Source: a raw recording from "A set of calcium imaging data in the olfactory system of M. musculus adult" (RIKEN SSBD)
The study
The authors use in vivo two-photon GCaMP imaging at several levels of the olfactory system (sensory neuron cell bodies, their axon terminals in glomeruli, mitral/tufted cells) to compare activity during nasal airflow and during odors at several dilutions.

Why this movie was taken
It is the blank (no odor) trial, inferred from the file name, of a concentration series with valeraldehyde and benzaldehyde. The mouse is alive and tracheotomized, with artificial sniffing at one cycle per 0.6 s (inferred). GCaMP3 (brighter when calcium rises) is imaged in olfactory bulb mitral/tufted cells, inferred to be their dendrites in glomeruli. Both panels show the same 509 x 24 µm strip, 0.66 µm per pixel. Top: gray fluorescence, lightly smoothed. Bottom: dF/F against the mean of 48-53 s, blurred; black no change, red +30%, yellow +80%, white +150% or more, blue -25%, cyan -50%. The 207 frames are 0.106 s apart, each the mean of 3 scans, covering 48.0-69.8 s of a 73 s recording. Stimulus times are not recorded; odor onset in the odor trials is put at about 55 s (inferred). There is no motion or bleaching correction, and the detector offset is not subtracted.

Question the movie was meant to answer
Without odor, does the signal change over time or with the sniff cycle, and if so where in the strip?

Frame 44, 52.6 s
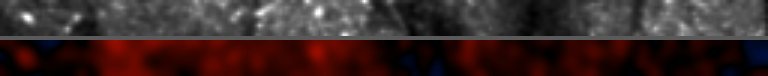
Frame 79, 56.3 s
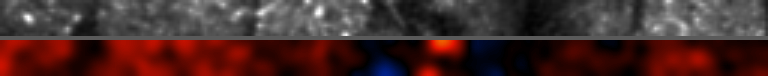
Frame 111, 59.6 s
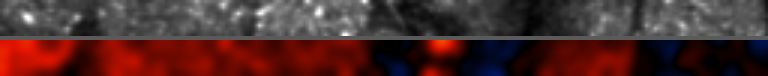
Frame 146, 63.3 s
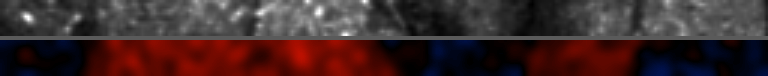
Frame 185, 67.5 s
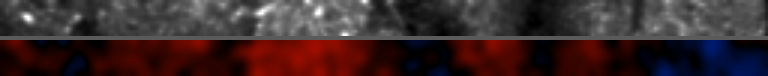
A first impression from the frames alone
A roughly 6 s stimulus-shaped, sniff-gated response in a nominally odor-free trial. Frames and kymograph: the left-end tufts are near baseline until about 55.4 s, then raised in sniff-rate peaks of about 25-30% with an elevated floor, and back at baseline by 61.8 s. The kymograph shows abrupt edges and a comb of peaks rather than a plateau. Peaks stay strong to about 59 s and then weaken before the offset. Earlier notes put odor responses at this same end in the same window. Inference: the blank carries a valve-linked stimulus, either trace odor or a change in airflow or pressure sensed by the nose. If it is airflow, the blank shows a glomerulus with unusually high mechanical sensitivity. If it is residue, low-dilution responses in this series contain a contaminant component. The movie alone cannot decide.

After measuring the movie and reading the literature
Blank smell trial contains a weak timed response
In one trial labelled as having no odor, one patch of a mouse's smell centre and a small spot nearby switch on for about six seconds at the time odor is given in other trials; a faint smell or solvent vapour is the likeliest cause, but a change in air pressure was not tested.

The tests that would settle the cause could not be run: there is no second blank, no flow step without odor, no solvent-only trial and no valve or vapor record. What follows separates what is seen in one blank trial of one mouse from what is inferred.

Seen. In the neuropil at the left end of the strip, taken as mitral/tufted dendrites, fluorescence sits at baseline until about 55.5 s, rises sniff by sniff to peaks of 23-31% on a raised floor, and returns to baseline by 61.8 s. All 4 window blocks of 1.3 s lie at 15-21%; none of 30 control blocks, from this trial and the pre-odor time of four others, exceeds 3.5%. The image does not move and an adjacent dim region stays flat. Averaging three scans and blurring could not create so local and timed a change. A small spot, cut by the strip edges and missed by the first reader, rises more (41-55%). It also shows an onset transient in the 4 odor movies, weakly in one of its two pieces with benzaldehyde. The odor movies begin to respond at 54.98-55.41 s, so the blank probably contained the valve event.

Inferred. The first reader left air or odor open, and it stays open, with odor favoured at about 60%. The best sniff follower, block 2, keeps its amplitude (10.6 to 10.8%) and phase, while the left end follows the sniff weakly before the window (2.7%). That speaks against a general increase in sniff drive and against the left end being unusually sensitive to the sniff rhythm. Other measurements go the other way: sniff amplitude rises modestly in block 1 and R1, the trend across regions is not significant, and the blank's pattern resembles none of the four odor movies (correlations 0.09-0.23). A flow or pressure step keeps about 27%. Pressure-sensitive glomeruli are known in the ventro-lateral bulb (PMC6768483), the nearest paper opened.

Plain valeraldehyde residue is unlikely: in 2 of 2 dilute trials R1 responds about 1.7 times as much as the left end and block 1 is suppressed, whereas in the blank R1 reaches 0.28 and block 1 rises. Trace benzaldehyde, seen at one dose only, is not excluded. If falling brightness reflects trial order, the blank came first, which would weaken any carry-over from this series.

The practical point is modest. This one blank is not a stimulus-free control between 55.5 and 61.8 s; 48-55 s is cleaner. Blank and solvent controls are routine. The likely source paper could not be read, and its Figure 6/S6 may already plot this trial.

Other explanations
1. Flow or pressure step at valve switching (about 27%). For: sniff amplitudes rise in the left end, block 1 and R1; the spot responds at onset whatever the odor; sensitivity to steady pressure need not track sniff sensitivity; ventro-lateral glomeruli respond to air/vacuum changes (PMC6768483). Against: block 2 unchanged; that paper did not see this in dorsal glomeruli. The recording site within the bulb is not given, so the second point is weak.

2. Valeraldehyde carry-over (about 4%). Against: checks (R1 responds about 0.1 s before the left end in 2 of 2 dilute trials). Pattern at doses below 1:8100 was not seen.

3. Benzaldehyde carry-over: counted within the 60%, not separable. For: block 1 is among the first responders at 1:900 (55.41 s). Against: pattern correlation 0.22, one dose only.

4. Spontaneous episode (about 5%). Against: 0 of 30 control blocks reach the level and the timing matches odor trials. With one blank, coincidence is not excluded.

5. Mislabelled trial with a very dilute odor (about 3%). Label is from the file name; not excluded.

6. Motion, focus or laser artefact, or averaging (below 1%): checks.

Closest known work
Nearest: PMC6768483 (passages read). Clean-air and vacuum switching changes responses of ventro-lateral glomeruli. Same: a stimulus-timed response without odor. Differs: sensory-neuron input, lateral bulb, attributed to pressure; dorsal glomeruli lacked it. Left as new here: only one example in mitral/tufted neuropil, in one mouse, with cause unknown.

PMC9352350 (passages read): blank and solvent controls, washing to limit adsorption and inter-trial contamination; glomeruli respond at picomolar to nanomolar levels, benzaldehyde at about 8E-11 M. Explains why trace vapor could drive one glomerulus; the passages read report no such blank response.

PMC3610170 (passages read): mitral/tufted fluorescence follows sniffs in clean air, rising with rapid sniffing. Differs: awake, not valve-timed.

PMC3027679 (passages read): deodorized airflow entrains activity in rat bulb. Differs: rhythm, not a timed episode.

PMC5517565 (passages read): separate Teflon tubing against cross-contamination; method precedent only.

PMC7378796 (passages read): sniff-locking in sensory and projection neurons; cites Iwata 2017.

PMC3578271 (passages read): juxtaglomerular ON, OFF and inhibited cells; a possible class for the spot, identity not shown.

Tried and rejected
- Global optical change: rejected; the dim region is flat and block 2 barely rises.
- Motion: rejected.
- Chance fluctuation of the left end: 0 of 30 control blocks.
- Ranking regions by sniff amplitude to separate air from chemical: not significant.
- Recording order from brightness or field shift, to ask whether odor came before the blank: brightness falls from the blank (66.7) through valeraldehyde to benzaldehyde 1:900 (50.8), which cannot be separated from focus and was not used. If it is bleaching, the blank came first, which would argue against carry-over from this series.
- Onset-phase test of one fixed valve time: odor onsets at phase 0.47-0.60, blank 0.80; suggestive only, frames are 0.106 s apart.
- Automatic offsets for regions without a clear response in a check are fallback values and were ignored; the left-end fallback in valeraldehyde 1:100 reflects adaptation and rebound.
- The first registration failed on a software argument, repeated in a check.

